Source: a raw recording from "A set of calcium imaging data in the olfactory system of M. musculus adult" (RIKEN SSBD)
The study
The authors use in vivo two-photon GCaMP imaging in adult mice, from sensory neurons in the nose to mitral/tufted cells of the olfactory bulb, to compare activity during nasal airflow and during odors at several dilutions.

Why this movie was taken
It is one trial of a concentration series with octylamine, 'Pna' (probably phenethylamine) and blank trials, allowing comparison across odors and dilutions. This trial is octylamine 1:300 (read from the file label) in a tracheotomized mouse under artificial sniffing, one cycle per 0.6 s (inferred). GCaMP3 (brighter when calcium rises) reports mitral/tufted cells, probably their dendrites in glomeruli (inferred). Both panels show the same 509 x 24 µm strip, 0.66 µm per pixel. Top: fluorescence in gray, lightly smoothed. Bottom: blurred dF/F against the 48-53 s mean; black no change, red +30%, yellow +80%, white +150% or more, blue -25%, cyan -50%. 207 frames, 0.106 s apart, each averaging 3 scans, cover 48.0-69.8 s of a 73 s recording. Odor onset, about 55 s, is inferred, not recorded; odor offset and sniff phase are unknown. No motion or bleaching correction.

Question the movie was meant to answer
Does fluorescence in the strip change around the odor presentation or with the sniff cycle, and if so where, when and in which direction?

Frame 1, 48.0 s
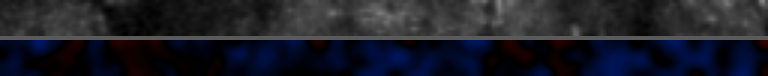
The mitral and tufted cells here, the output neurons of the olfactory bulb, are resting before the odor arrives. Each normally sends an apical dendrite into one glomerulus, where axons of sensory neurons sharing one odorant receptor release glutamate onto it; periglomerular and short-axon cells there can dampen that drive. Depolarization and spiking let calcium into the dendrites, so GCaMP3 brightens within about 0.1 s and fades over a few tenths of a second. The granular, brighter patches, separated by darker gaps, are probably glomerular tufts of dendrites, with at least three along the strip. The widest dark gap is not empty: half of it, about 60 µm, responds to the probable phenethylamine in a companion trial, so it probably holds a dim glomerulus. Other gaps could be periglomerular cell bodies, vessels or poorly labelled tissue.

Tracheotomy separates nasal airflow from breathing, so artificial sniffs drive the nose at a fixed rhythm. Airflow alone can excite sensory neurons in other work, so resting dendrites may already follow it. Octylamine should then reveal which glomeruli gain or lose activity.

At 48.0 s calcium sits near its baseline mean: most of the strip, including the central and right patches, is slightly below it, and a few small areas are slightly above. No patch stands out as active. The shallow, widespread dip could be a trough between sniffs, but photon noise or slight movement would look the same in one frame.

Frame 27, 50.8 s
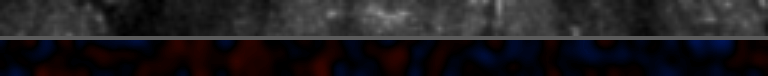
The mitral/tufted dendrites are still at rest, but their calcium already rises and falls with the 0.6 s artificial-sniff interval, with no lasting gain or loss in any putative glomerulus. The left-hand patch, central tufts and right-hand patch crest together near 48.2, 48.8, 49.4, 50.0 and 50.6 s, about 3-8% above baseline, and dip about 3-6% below it in between. At 50.8 s they are falling from the fifth crest. The first patch, between the wide gap and the central tufts, swings by only 2-4%, and the tissue just beyond the central tufts hardly swings at all, with a faint tendency to run opposite.

Airflow exciting sensory neurons probably drives this rhythm. In rats, deodorized air moved through the nose entrains mitral/tufted cells, and the slow rhythm in the bulb is absent when nasal flow stops [PMC3027679]; a companion trial without odor shows the same 0.6 s swings in the same patches. Their size changes at the patch borders and the tissue slides sideways by far less than a micrometer, so lateral movement does not explain them. A small focus shift paced by the sniffs remains possible.

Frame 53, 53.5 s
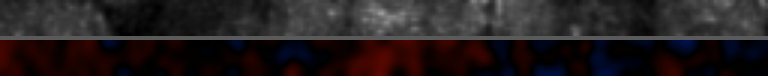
The mitral/tufted dendrites keep following the 0.6 s rhythm at rest, and no putative glomerulus has made a lasting change before the inferred odor onset. Calcium in the left-hand patch, central tufts and right-hand patch crests near 51.2, 51.8, 52.4 and 53.0 s and dips near 51.5, 52.1, 52.7 and 53.3 s, mostly within 5% of baseline. By 53.5 s the next crest is building, with the central tufts about 5% and the left-hand patch about 3% above their means. The period matches the artificial sniff and does not drift, so sniff coupling is well supported even though the sniff phase was not recorded.

The right-hand patch dips deepest, to about 8% below baseline at 52.1 and 53.3 s, and its average begins to sink; it sinks as much in a trial without odor, so slow drift is likely there. The tissue just beyond the central tufts swings only 1-2%, weakly opposite to its neighbors. Glomeruli whose sensory input follows different airflow phases could produce that opposition, as could small rhythmic movement of the bright structures at the seam.

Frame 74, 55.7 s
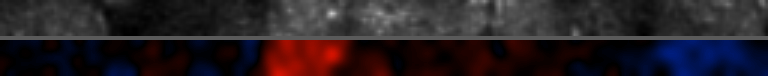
Mitral/tufted dendrites in one putative glomerulus, just left of the central tuft, have probably begun responding to octylamine. Their GCaMP3 signal is still at baseline at 55.6 s and stands about 18% above it one frame later, across a patch about 55 µm wide. The rise stops sharply at the dark gap on its left and mostly spares neighboring tufts, as expected if receptor-specific sensory axons release glutamate into one glomerulus. A focus shift would less easily make so confined a change, and this patch joins the resting rhythm only weakly. Persistence is still untested.

The right-hand patch is about 7% low at 55.7 s, but its earlier troughs at 53.3, 53.9 and 54.5 s were as deep, so odor-evoked inhibition is not shown.

Until then the resting rhythm continues, with the central tufts cresting at 53.6, 54.2, 54.8 and 55.4 s and dipping in between. Airflow-driven input is the likely cause, because the same rhythm runs in a trial without odor and the tissue barely slides sideways; a small focus shift cannot be excluded.

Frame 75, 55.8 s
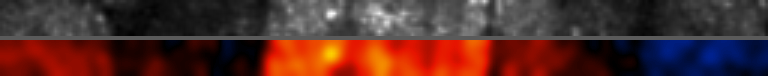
The mitral/tufted dendrites are now responding strongly to octylamine, and the response has spread beyond the first patch. Within one frame, about 0.1 s, that patch climbs from 20-30% to roughly 40-75% above baseline, and the central tufts beside it jump from near baseline to 30-60%. Together they span about 150 µm, enough for two glomeruli, so my earlier reading that neighboring tufts were mostly spared described only the leading edge. The rise stops at the dark gap on one side and a narrow dark seam on the other, and the gap stays near baseline. That favors calcium entry over movement.

The one-frame lag between patches could reflect receptors with different sensitivity to octylamine; in other work, shared glutamate and electrical coupling synchronize dendrites within a glomerulus.

The left-hand patch and the tissue beyond the seam gain about 15-20%, perhaps weaker input, still unproven. The right-hand patch stays low, consistent with lateral inhibition but also with its earlier dips.

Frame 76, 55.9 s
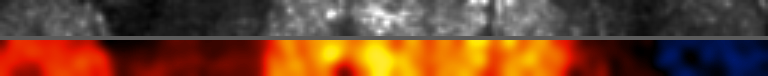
Octylamine is now recruiting mitral/tufted dendrites in more putative glomeruli. The patch beyond the seam, about 55 µm wide, makes the largest jump, from 15-20% to roughly 45-65% above baseline, and the left-hand patch reaches about 30%. That makes the weak gains I called unproven at 55.8 s probably real responses. The central tufts climb to about 60-85%, while the first patch gains little more, so its fast rise is already slowing.

Each patch thus rises steeply about 0.1 s after the one before. Differing receptor sensitivity probably sets this order, since the left-hand patch responds across a roughly 100 µm gap that gains only about 10%, perhaps from out-of-focus light. Excitation passing between neighboring glomeruli cannot be excluded.

The patch beyond the seam probably includes the tissue that earlier dipped as its neighbors rose, so that opposition is not fixed. The right-hand patch stays slightly below baseline, no deeper than before; inhibition remains possible but unproven.

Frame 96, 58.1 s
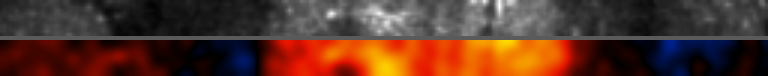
The mitral/tufted dendrites hold their octylamine response for about two seconds, renewed by successive sniffs. After a drop at 56.2 s, calcium crests near 56.5, 57.1 and 57.7 s, one 0.6 s sniff interval apart. The second burst is the largest so far in every patch: about 110% above baseline beyond the seam, 94% in the central tufts, 79% in the first patch and 49% in the left-hand patch.

The patches share this rhythm at different phases. The first patch crests and falls earliest, the central tufts follow by about 0.07 s, and the patch beyond the seam and the left-hand patch by about 0.12 s. At 57.3 s the first patch has therefore already lost much of its burst while the patch beyond the seam is still near its crest. Such ordered delays support separate glomerular input; uniform movement would not easily produce them.

The left-hand patch then weakens from burst to burst, to about 29% by 57.7 s, and the first patch to about 61%, while the central tufts lose little. Adaptation of receptors or inhibition of sensory terminals could cause this.

The right-hand patch returns to baseline at each crest and dips between, as it does without odor, so odor-evoked inhibition is not shown.

By 58.1 s all responding patches have fallen, the left-hand one to about 10%, as another sniff trough is due.

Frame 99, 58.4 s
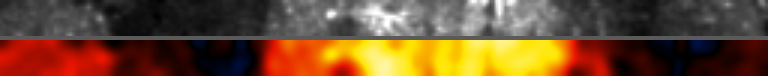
The mitral/tufted dendrites are driven again, probably by the next sniff of octylamine, so the fall at 58.1 s was a trough rather than early decay. Calcium returns in much the same order as at odor onset: the first patch and central tufts gain by 58.2 s, while the patch beyond the seam is still slipping and the left-hand patch is near its low. Those two then climb through 58.3 and 58.4 s, to roughly 90-120% and 30% above baseline. The central tufts exceed 100% in places, whereas the first patch levels off near 50%.

This repeat, about 2.5 s after the first recruitment, fits four 0.6 s cycles. Each glomerulus probably has its own response latency and strength; movement would not easily reproduce that sequence while the neighboring gap stays near baseline.

The right-hand patch dips deepest at 58.2 s and is nearly at baseline by 58.4 s, arguing further against steady inhibition. Delayed airflow-driven input or movement could explain its swings.

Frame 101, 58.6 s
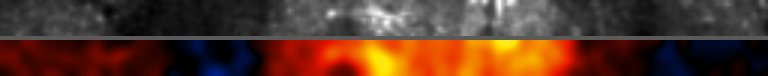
The mitral/tufted dendrites are clearing calcium after the latest sniff-locked burst, probably because receptor input and spiking pause while pumps and exchangers export calcium. The fall heads for a trough about 0.6 s after the one at 58.1 s, as the sniff rhythm predicts. The central tufts drop by 58.6 s to roughly 40-80% above baseline and the first patch to about 20-25%. The patch beyond the seam holds most of its signal at 58.5 s, then falls to roughly 30-70%, in keeping with its later rise. The left-hand patch also rose late but fades at once, from about 23% to 10%, suggesting a weaker, briefer drive.

The strong patches stay well above rest, so successive sniffs probably add to calcium not yet cleared.

Each patch keeps its own delay as it falls, which a focus shift shared by the whole strip would not produce. The dip of the right-hand patch is no deeper than its resting troughs. The edge of the dark gap beside the first patch, however, is about 3% below baseline while its neighbor is driven; this is the side of the gap that probably holds a dim glomerulus, so lateral inhibition or reduced input is possible there, though still small.

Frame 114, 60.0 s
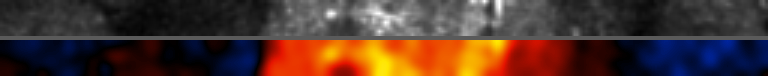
The mitral/tufted dendrites are still being driven on each sniff, but the octylamine response is weakening unevenly. Calcium rebounds from the 58.6 s trough in the familiar order: by 58.8 s the first patch and central tufts have risen while the patch beyond the seam has fallen, and by 59.0 s that patch and the left-hand one have recovered. Further troughs near 59.2 and 59.8 s, with a rebound at 59.5 s, keep the 0.6 s cycle, and by 60.0 s the first patch and central tufts have turned upward again.

The central tufts crest at about 85% above baseline in both bursts, as they did at 58.3 s, and the first patch loses little, from about 51% to 47%. The patch beyond the seam instead falls from about 80% at 58.4 s to 65% and then 53%, and the left-hand patch from 23% to 16% and then 12%, reaching baseline in its last trough. Such uneven loss points to receptor adaptation or feedback inhibition of sensory terminals in those glomeruli; uniformly thinning odor would less easily spare the central tufts.

The right-hand patch keeps swinging around a mean about 5% low. It is low in a trial without odor too, so delayed suppression is not shown.

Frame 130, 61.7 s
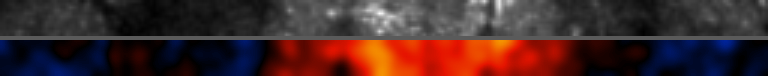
The mitral/tufted dendrites still follow the sniffs, and their octylamine response has settled onto a plateau that differs between glomeruli. Calcium is high near 60.1, 60.7 and 61.3 s and low near 60.5, 61.1 and 61.7 s, the expected 0.6 s cycle. The central tufts return to about 81% above baseline each time, close to their 86% at 58.3 s. The first patch reaches 43-46%, the patch beyond the seam about 47-56% and the left-hand patch only 7-10%, which is roughly 60% and a third of what the last two reached at 58.4 s.

Such uneven loss suggests glomerulus-specific adaptation or feedback inhibition rather than odor leaving, though thinning odor could spare the most sensitive glomeruli. In other work, glutamate release in some glomeruli adapts over successive inhalations while in others it does not [PMC8059884]. The first patch still leads, falling from 60.1 to 60.3 s as the patch beyond the seam climbs and crests.

The right-hand patch nears baseline at each high and dips at each low, as at rest, arguing against steady suppression; airflow probably drives it. The strip of the dark gap beside the first patch is now about 5% below baseline, whereas it is slightly above it in a trial without odor, so reduced activity there is plausible. The fall at 61.7 s may be only another trough.

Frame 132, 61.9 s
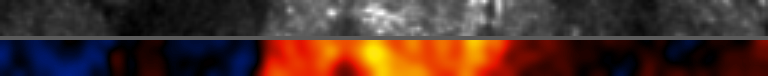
The mitral/tufted dendrites are driven by another sniff, so the fall at 61.7 s was a trough and effective octylamine input has not ended. Calcium returns first where it always does: the first patch rises from about 15% to 29% above baseline by 61.8 s while the central tufts barely move, and by 61.9 s the first patch reaches about 38% and the central tufts about 54%. The patch beyond the seam meanwhile falls from about 22% to 12%. Such opposite changes on either side of the seam fit separate glomerular latencies better than uniform movement.

The burst is already smaller than the last. One cycle earlier, near 61.2-61.3 s, the central tufts passed 69% on the way to 81%, and the later patches had begun to climb. Effective drive is therefore probably falling, most clearly in the glomeruli that respond late.

The left-hand patch should be rising toward a crest, which it has done on every cycle since before the odor, but stays about 6% below baseline. It keeps rising on schedule at this time in a trial without odor, so bleaching is a poor explanation; lost input or inhibition is more likely. The right-hand patch rises from below baseline to about 4% above it, further weakening the case for its steady suppression.

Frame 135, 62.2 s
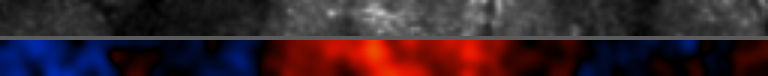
The mitral/tufted dendrites are clearing calcium after a burst that failed to recruit all the glomeruli, so the octylamine response is probably now ending. The central tufts crest at only about 54% above baseline near 61.9 s, against 81% one cycle earlier, then drop to roughly 15-35% by 62.2 s, while the first patch slides to about 14%. The patch beyond the seam normally climbs as these early patches level off, but this time it sinks to about 5%. The left-hand patch also misses its crest and goes on falling, to about 10% below baseline.

The sniff probably delivered less effective drive, enough only for the strongest glomeruli, as thinning odor would produce; adaptation or feedback inhibition could also contribute.

The poorly labelled gap barely changes, so movement alone cannot explain the fall. The right-hand patch does the reverse of the driven ones, reaching about 11% above baseline at 62.0 s, its highest crest so far, before returning near baseline. A rise there also follows the odor response in the other odor trials and is largest with phenethylamine, so a small odor-offset response is possible; its resting crests are nearly as high, so one peak does not prove it. The timing fits an approaching sniff trough, so the next cycle should show whether odor drive has ended.

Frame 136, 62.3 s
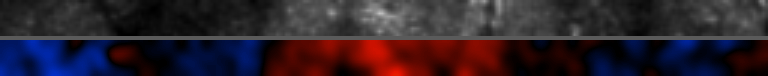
The mitral/tufted dendrites are still clearing calcium into the expected sniff trough, with no new drive visible yet. The central tufts lose the most, falling from about 24% to 15% above baseline. The first patch slips from about 14% to 10%, and the patch beyond the seam fades almost to baseline, so its turn in this cycle has passed without a recovery.

The central tufts are now far below the 40-80% they kept in the 58.6 s trough, so little calcium is carried over between sniffs. That supports declining octylamine drive, probably because less odor reaches the receptors, with adaptation or feedback inhibition also possible. The largest loss is in strongly driven dendrites while the dark gap changes little, which favors calcium clearance over movement.

The left-hand patch has sunk to about 11% below baseline, nearly twice as deep as any resting trough, while the right-hand patch stays within its usual range. A fall confined to a glomerulus that octylamine had driven suggests post-odor suppression, through fading sensory input or local inhibition; bleaching or drift would not easily single it out. The first patch should lead any next burst, so whether it rises within about 0.2 s will be telling.

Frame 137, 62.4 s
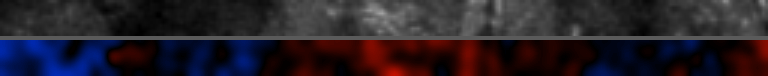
The mitral/tufted dendrites keep clearing calcium at the moment the next sniff should have begun driving them. The first patch started its last rise by 61.8 s, so at one cycle per 0.6 s it should be climbing again by 62.4 s. Instead it slips from about 10% to 4% above baseline. The central tufts fade from roughly 15% to 9%, with a narrow strip beside the seam holding its signal best, and the patch beyond the seam remains close to baseline.

Effective octylamine drive has therefore probably ended or become too weak to recruit even the leading glomerulus, leaving pumps and exchangers to remove residual calcium. One late or small sniff response could still appear in the next frame or two, so odor offset is not established.

The left-hand patch stays about 10% below baseline, deeper than any resting trough, and does not begin the upswing that airflow gave it before the odor. The dark gap changes little, and the right-hand patch is already rising with its usual rhythm. Post-odor suppression of the left-hand glomerulus is therefore plausible, while no rebound is evident.

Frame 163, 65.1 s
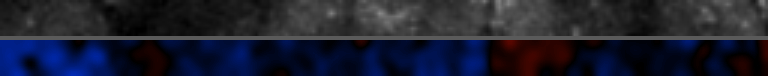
The mitral/tufted dendrites have lost their octylamine drive, and some glomeruli now fall below their earlier rest. By 62.8 s the first patch and central tufts have cleared their last calcium, and no burst follows through 65.1 s.

The left-hand patch sits about 10% below baseline and its 0.6 s swings nearly vanish, from about 9% peak to trough before odor to about 1-2%. The central tufts are 5-6% low with swings reduced to about a quarter, and the dim glomerulus in the gap is 4-8% low and almost still. The right-hand patch keeps full swings, cresting at 62.6, 63.1, 63.8, 64.3 and 64.9 s. Sniffing therefore continues, and neither bleaching nor movement of the whole strip would silence only some glomeruli. In a trial without odor these patches stay near baseline and keep their rhythm, whereas the left-hand suppression recurs with octylamine at weaker dilutions.

This is probably post-odor suppression. Adapted sensory neurons responding less to airflow, or local inhibition, could cause it; in other work, suppressed mitral/tufted calcium nearly always comes with reduced glutamate input [PMC8059884].

The patch beyond the seam stays within about 3% of baseline until 64.5 s, then begins weak swings to 5-7% above it, opposite in phase to the right-hand patch.

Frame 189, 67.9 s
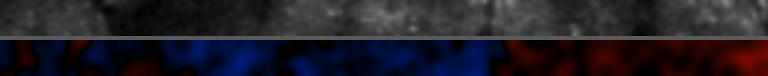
The mitral/tufted dendrites suppressed after octylamine are beginning to follow airflow again, at different rates. The left-hand patch recovers crest by crest, from about 8% below baseline at 65.6 s to 4% below at 66.2 s and near baseline by 67.9 s, and its 0.6 s swings regrow to more than half their size before odor. A recovery of both level and rhythm fits fading adaptation or inhibition, not bleaching. The first patch and central tufts stay about 3-9% low at every moment with weak swings and no burst, and the dim glomerulus in the gap stays low and almost still; suppression could hold them there, though slow drift may contribute to the gap.

The right-hand patch crests every 0.6 s, near 65.6, 66.2, 66.7, 67.4 and 67.9 s, about 3-9% above baseline, and dips about 5% below between. This is the rhythm it has kept since before the odor, so airflow without odor probably drives it.

The patch beyond the seam runs opposite, with crests that grow from about 8% to 12% midway between those of the right-hand patch. Glomeruli excited at different airflow phases could alternate this way. Small movement of the bright structures at the seam may add to it.

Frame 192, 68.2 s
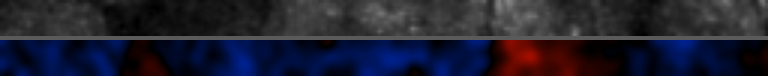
The mitral/tufted dendrites continue the odor-free rhythm, seen here through about half of a 0.6 s cycle. The right-hand patch falls from about 5-6% above baseline at 67.9-68.0 s to 4% below by 68.2 s. The left-hand patch falls with it, from baseline to about 6% below. The patch beyond the seam climbs meanwhile from about 3% to 11%, strongest close to the seam. Airflow reaching glomeruli with different receptor latencies could produce this alternation.

The right-hand fall is within GCaMP3's reach: it is a smaller share of the total signal than the patches lost between octylamine bursts in a similar time. The seam itself stays put to within about half a micrometer while the edge of the gain moves by several, as expected where two neighbors swing in opposite directions. A small up-and-down shift of the bright structures at the seam may still add to the gain there.

The first patch and central tufts stay about 4-7% below baseline, so neither octylamine-driven glomerulus restarts. The left-hand patch's dip is the trough of its returning rhythm, not a loss of its recovery, since its level remains above that at 65.1 s.

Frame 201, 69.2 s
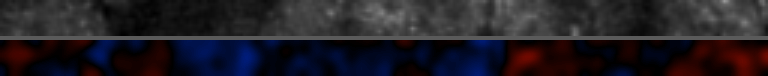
The mitral/tufted dendrites driven by octylamine show no new burst, while the odor-free rhythm runs through more than one further cycle. The right-hand patch crests near 68.5 s, about 9% above baseline, and near 69.1 s, about 5%, continuing the 0.6 s spacing. The patch beyond the seam does the reverse, falling to about 5% at both crests and reaching about 14% on average, and 25% in places, at 68.8 s.

The left-hand patch brightens at the same two moments as the right-hand one, each time returning to baseline from about 8% below, so its rhythm has regained nearly its size before odor. The central tufts lift only from about 9% to 3% below, and the first patch hardly moves. Airflow probably excites these glomeruli together. Whole-strip movement is an unlikely cause, because the left-hand rhythm had nearly stopped after odor while the right-hand one continued, and the seam does not slide.

The alternation beyond the seam is less certain. A weaker version occurs before odor and without odor, so glomeruli following different airflow phases could produce it, but slight vertical or focus movement at the seam could too.

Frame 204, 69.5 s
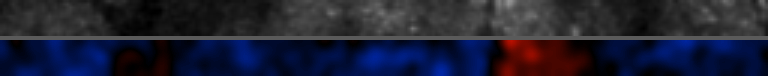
The mitral/tufted dendrites show no return of octylamine drive; the odor-free rhythm simply swings into its opposite phase. The right-hand patch falls from about 1% above baseline to 6% below and the left-hand patch from baseline to 7% below, both mostly by 69.4 s, and the central tufts deepen from about 4% to 8% below. The patch beyond the seam climbs meanwhile from about 7% to 13% above baseline, up to about 15% close to the seam, then eases slightly by 69.5 s. This crest comes about 0.6 s after its last, near 68.8 s.

The broad dip is therefore probably the trough between sniffs, not inhibition. It comes on time, involves the same patches as before the odor, and is no faster than the falls between octylamine bursts. The gain beyond the seam again seems to spread toward the seam as it strengthens, but the seam itself stays in place, so the spread mainly marks where opposite swings meet.

The left-hand patch now rises and falls almost as widely as before odor, which continues its recovery and argues against a slow loss of signal there.

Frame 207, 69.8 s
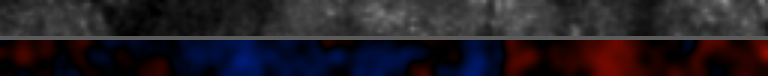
The mitral/tufted dendrites swing back into the other phase of the odor-free rhythm, with no return of octylamine drive. The right-hand patch recovers from its dip to about 4% above baseline by 69.8 s, roughly 0.6 s after its 69.1-69.2 s crest, and the left-hand patch rises with it to about 2%. The patch beyond the seam falls from about 11% to 4%. The largest gain, about 10-13%, appears within one frame, between 69.6 and 69.7 s, in a zone about 30 µm wide of weakly labelled tissue between that patch and the right-hand one. Airflow could excite dendrites there, but a change this abrupt in dim tissue could equally be a slight focus shift, and it appears only in the last two frames.

The first patch and central tufts stay about 3-4% below baseline. Across the movie, the ordered, glomerulus-specific bursts from about 55.7 to 62 s are the octylamine response. The 0.6 s rhythm before and after it is probably airflow-driven, because it also runs without odor and was lost after octylamine in some glomeruli while others kept it. That loss, with the left-hand patch's dip and recovery, is probably post-odor suppression of unknown cause.

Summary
Mitral and tufted cells receive glutamate from receptor-specific sensory axons in glomeruli; depolarization and spiking admit calcium, which GCaMP3 reports, and pumps and exchangers then remove it. From 48.0 to about 55.6 s the dendrites follow a 0.6 s rhythm, the artificial-sniff interval, swinging up to about 5% either side of rest. Octylamine then recruits putative glomeruli in sequence: the first patch by 55.7 s, the central tufts by 55.8 s, and the patch beyond the seam and the left-hand patch by 55.9 s. The right-hand patch is not recruited.

Until about 62 s calcium bursts once per 0.6 s. The burst near 56.5 s is among the largest everywhere, at about 110% beyond the seam, 94% in the central tufts, 79% in the first patch and 49% in the left-hand patch. By 61.3 s the central tufts still reach 81%, but the others only 47%, 43% and 8%. A last, partial burst near 61.9 s clears by about 62.8 s.

Afterwards the left-hand patch sits about 10% below baseline and nearly loses its rhythm, then regains most of both by 69 s. The central tufts stay 5-6% low with reduced swings. The right-hand patch keeps its rhythm throughout.

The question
Yes. Fluorescence rises at the inferred odor onset in four putative glomeruli, and with the sniff interval before, during and after it. A trial without odor shows no such bursts but the same 0.6 s rhythm, so the bursts need an odor; the probable phenethylamine drives mainly another glomerulus, inside the dark gap, so they also depend on which odor. Sniff phase was not recorded, so coupling rests on the matching period. The odor-free rhythm is probably airflow-driven: deodorized air entrains mitral/tufted cells in rats [PMC3027679], the tissue slides sideways by only about 0.1 µm, and after octylamine some glomeruli lose the rhythm while others keep it. A small focus contribution remains possible, especially beyond the seam. Decreases also occur. The right-hand patch's dips match the blank and show no inhibition, but the left-hand dip after odor recurs at weaker dilutions and is absent in the blank, so bleaching does not explain it.

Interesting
1. Octylamine sets the order of glomeruli within each sniff: the central tufts follow the first patch by about 0.07 s, and the left-hand patch and the one beyond the seam by 0.11-0.12 s. At rest the patches crest nearly together, so odor advances the first patch by about 0.2 s. The lags are nearly the same at 1:900 and 1:8100, so order may mark odor identity more than concentration. I am confident of the order, less of its cause. Faster imaging with recorded sniff phase and several odors would test it.

2. Glomeruli adapt unequally. The left-hand patch loses over 80% of its peak and the first patch and the one beyond the seam about half, while the central tufts lose about 15%. The left-hand loss is milder at weaker dilutions, in keeping with stronger adaptation at higher concentration in other work [PMC8059884], although the first patch does not follow that pattern. Adaptation or presynaptic inhibition fits better than uniformly thinning odor. Imaging sensory terminals with and without GABA-B block would separate these.

3. After odor, the left-hand glomerulus falls below rest and stops following airflow for about two seconds, then recovers. Adapted sensory neurons or local inhibition could cause this; I am fairly confident it is neural. Imaging glutamate release in the same glomeruli, with a calcium-insensitive reference, would tell which.

